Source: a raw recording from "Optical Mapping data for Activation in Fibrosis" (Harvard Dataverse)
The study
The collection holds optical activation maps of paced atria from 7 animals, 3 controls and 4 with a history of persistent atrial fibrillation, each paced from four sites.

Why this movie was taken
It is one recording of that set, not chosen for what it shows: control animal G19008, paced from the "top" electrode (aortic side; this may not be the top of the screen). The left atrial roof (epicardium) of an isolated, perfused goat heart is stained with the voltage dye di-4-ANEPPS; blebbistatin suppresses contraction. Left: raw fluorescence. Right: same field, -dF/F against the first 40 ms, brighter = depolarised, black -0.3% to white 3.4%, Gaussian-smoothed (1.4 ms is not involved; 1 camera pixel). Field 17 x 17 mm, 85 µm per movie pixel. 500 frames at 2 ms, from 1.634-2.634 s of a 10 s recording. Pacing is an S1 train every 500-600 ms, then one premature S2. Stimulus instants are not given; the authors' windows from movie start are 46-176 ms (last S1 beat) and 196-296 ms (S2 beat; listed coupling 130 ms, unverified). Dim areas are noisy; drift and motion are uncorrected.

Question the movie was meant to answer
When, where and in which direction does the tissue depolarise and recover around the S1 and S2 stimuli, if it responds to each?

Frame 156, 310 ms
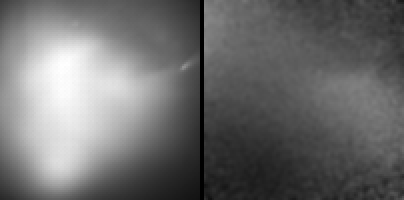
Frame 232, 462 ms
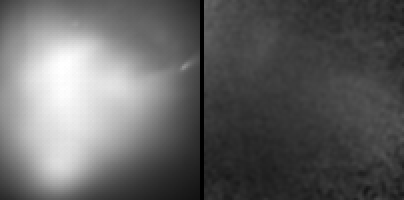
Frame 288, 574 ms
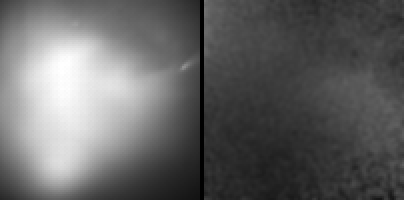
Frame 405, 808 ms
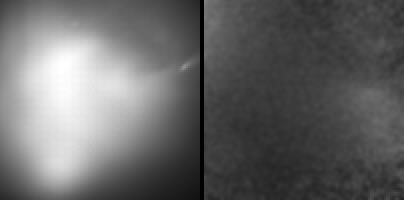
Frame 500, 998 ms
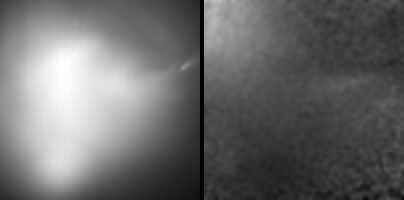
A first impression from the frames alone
The boundary band slips almost a full cycle behind the roof, changing from follower to apparent leader, while the lobe next to it keeps its place. The noted band times are about 389, 512, 674, 817 and 950 ms, giving intervals of about 123, 162, 143 and 133 ms. Over the same period the left margin keeps intervals of 120-128 ms and the lobe about 115-129 ms. The band's lag behind the preceding left-margin beat grows from about 22-26 ms to 66, 81 and then 92 ms. By the last two waves it fires ahead of the next left-margin beat, and near 817 ms it fires with the centre and just before the upper-left patch. The sheets agree: the lobe is lit without the band at 654 and 798 ms, and the band without most of the lobe at 684, 826 and 968 ms. From the third to the last beat the band therefore fires once less often than the left margin. Inference: after about 512 ms the band loses its usual input and is excited by another route, so it may be a weakly coupled strand or a deeper layer reaching the surface. The change from follower to leader coincides with the change in wave route and could help sustain the activity. The notes describe the band and lobe separating, but not this cumulative phase slip.

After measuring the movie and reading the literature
A thin atrial strip skips one beat, then re-locks
In one isolated goat atrium firing rapidly after a premature stimulus, a muscle strip about 4 mm long and 2 mm wide stopped following the patch beside it, fired late by itself once, and then fired twice with waves from the centre of the roof.

Not testable here: the strip's anatomy, its depth, why conduction failed, and whether it happens again in this heart. The evidence is one strip, five beats, one of six movies.

After a premature stimulus this control goat atrium kept firing about every 120 ms. The reader saw a thin band at the right tissue edge fall out of step while the lobe below kept its place. All five band times are real: 391.5, 513.0, 672.9, 818.5 and 951.4 ms. The signal is also in the raw panel, and measured motion is far below the 0.38 pixel needed to fake it, even allowing for the poor sensitivity of that test. No upstroke lies between 513 and 673 ms; one 30% as large would have been seen, one of 10% might not.

The description needs narrowing. The slip against the left margin is 0.57 cycle. Against the roof centre the lag is 38, 41 and 88 ms, a beat is omitted, then 4 and 9 ms: one late response, one skip, re-locking. In the last two beats activation runs rightward from the centre into the band, so the band follows. It precedes the roof patch in one of five beats, at 673 ms.

At S1 strip and surroundings fire together, so the separation is functional. It then parts from the lobe in three of five lobe beats. The likely account is a partly uncoupled strand. Two of three missed lobe beats arrive 95 and 64 ms after a band upstroke and can be put down to incomplete recovery (inference). The first cannot: the band had rested 132 ms. Nor does the lobe clearly drive the band, since at 513 ms the band fires 4-8 ms earlier. Its input at 673 ms is unknown; dim tissue above and right rises weakly just before (about 3 SD), or it may come from below. Light summed over depth could make a deep bundle look like a surface strip.

Could the 673 ms beat have started the next roof wave? The order fits, but along the line between them times jump from 672 to 686 ms without progression, so I lowered this to 0.1.

The same search finds no such strip in five other movies; G19004 shows broader drop-outs. The inferred source paper analyses only S1 and S2. Skipped beats, Wenckebach conduction and entrance block between layers are reported in human AF in PMC13098657. What is left is one clear optical example in a control atrium.

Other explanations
1. Deeper layer or endocardial bundle seen through the epicardium (a sub-form of the above), about 0.3. For: whole band within one frame at 673 ms (1 of 3 late beats), no surface wave tracked into it, blurred edges. Against: ordered rightward spread at 818 and 951 ms (2 of 3). Needs mapping of both surfaces or histology; not possible here.
2. Motion, glare or display artefact, about 0.03. About 0.38 px of shift would be needed for a 0.7% signal; known shifts of tissue under a still fixed pattern are recovered at only 26-40% of true size, yet the measured shift is at most 0.01 px. Against this dismissal: the band map correlates moderately with the brightness gradient (0.08-0.54 vertical, 0.20-0.61 horizontal), as expected also for a structure on a tissue edge.
3. Independent oscillator, about 0.05. Against: irregular intervals and 4-9 ms lag to the centre in 2 of 2 late beats.
4. Band as return limb of reentry: about 0.1 for the 673 ms beat, about 0.03 as sustaining mechanism. For: order lobe, band, patch in 1 beat. Against: the path from band to patch shows no progressive delay; times jump from 672 to 686 ms with no peak between, and five points over about 2.6 mm then peak together at 686-688 ms. The patch may have another source.
5. Unrecorded rapid pacing at about 120 ms, about 0.05. The listed protocol has a single S2; stimulus times are not given, so it cannot be excluded. It would not remove the local dissociation.

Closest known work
Nearest opened: PMC13098657 (find passages). Human left atrial posterior wall in AF: isolated non-conducted beats, Wenckebach conduction and sustained entrance block between endocardium and epicardium. Same: adjacent muscle not following 1:1. Differs: diseased human, two layers, electrodes. Left as new: one optical example of a narrow strip beside its neighbour on one surface in one control goat, with a late response, an omitted beat and re-locking to another wave.
PMC8496790 (opened): same preparation, inferred source; rate- and direction-dependent block, no post-S2 beats.
PMC7047215 (opened, find passages): model of endo-epicardial dissociation and breakthrough, citing Eckstein 2011 in goats, which I did not read.
PMC8658171 (abstract only): Bachmann's bundle block and AF inducibility; whether this band is that bundle is unknown.
PMC4729779 (Angel 2015, goats): not in the open collection, not read.

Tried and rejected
Smooth cumulative slip: rejected with the centre as reference. Leader at 818 and 951 ms: rejected, 2 of 2 follow the centre. Lobe as the band's usual driver: not supported, since the band leads at 513 ms. Surface conduction from band to patch: not shown. Motion: test sensitivity now measured.
Projection and excerpting: this movie is native 500 Hz with no frame averaging, but 2 ms frames, 1-pixel smoothing and my temporal smoothing cannot create a signal that is also in the raw panel. Light summed over depth could make a deep bundle look like a surface strip. The 1 s excerpt ends at 998 ms, so later re-locking and the band's next beat are unseen, and the one-fewer-beat count depends on that cut.
A 32-35 Hz ripple is clear in dim bottom tissue and creates false upstrokes there. The 32 Hz component in the band (2.9 grey levels) is not clean ripple, as it includes beat harmonics; band upstrokes are many times larger. A check and part of a check failed in code and were rerun.

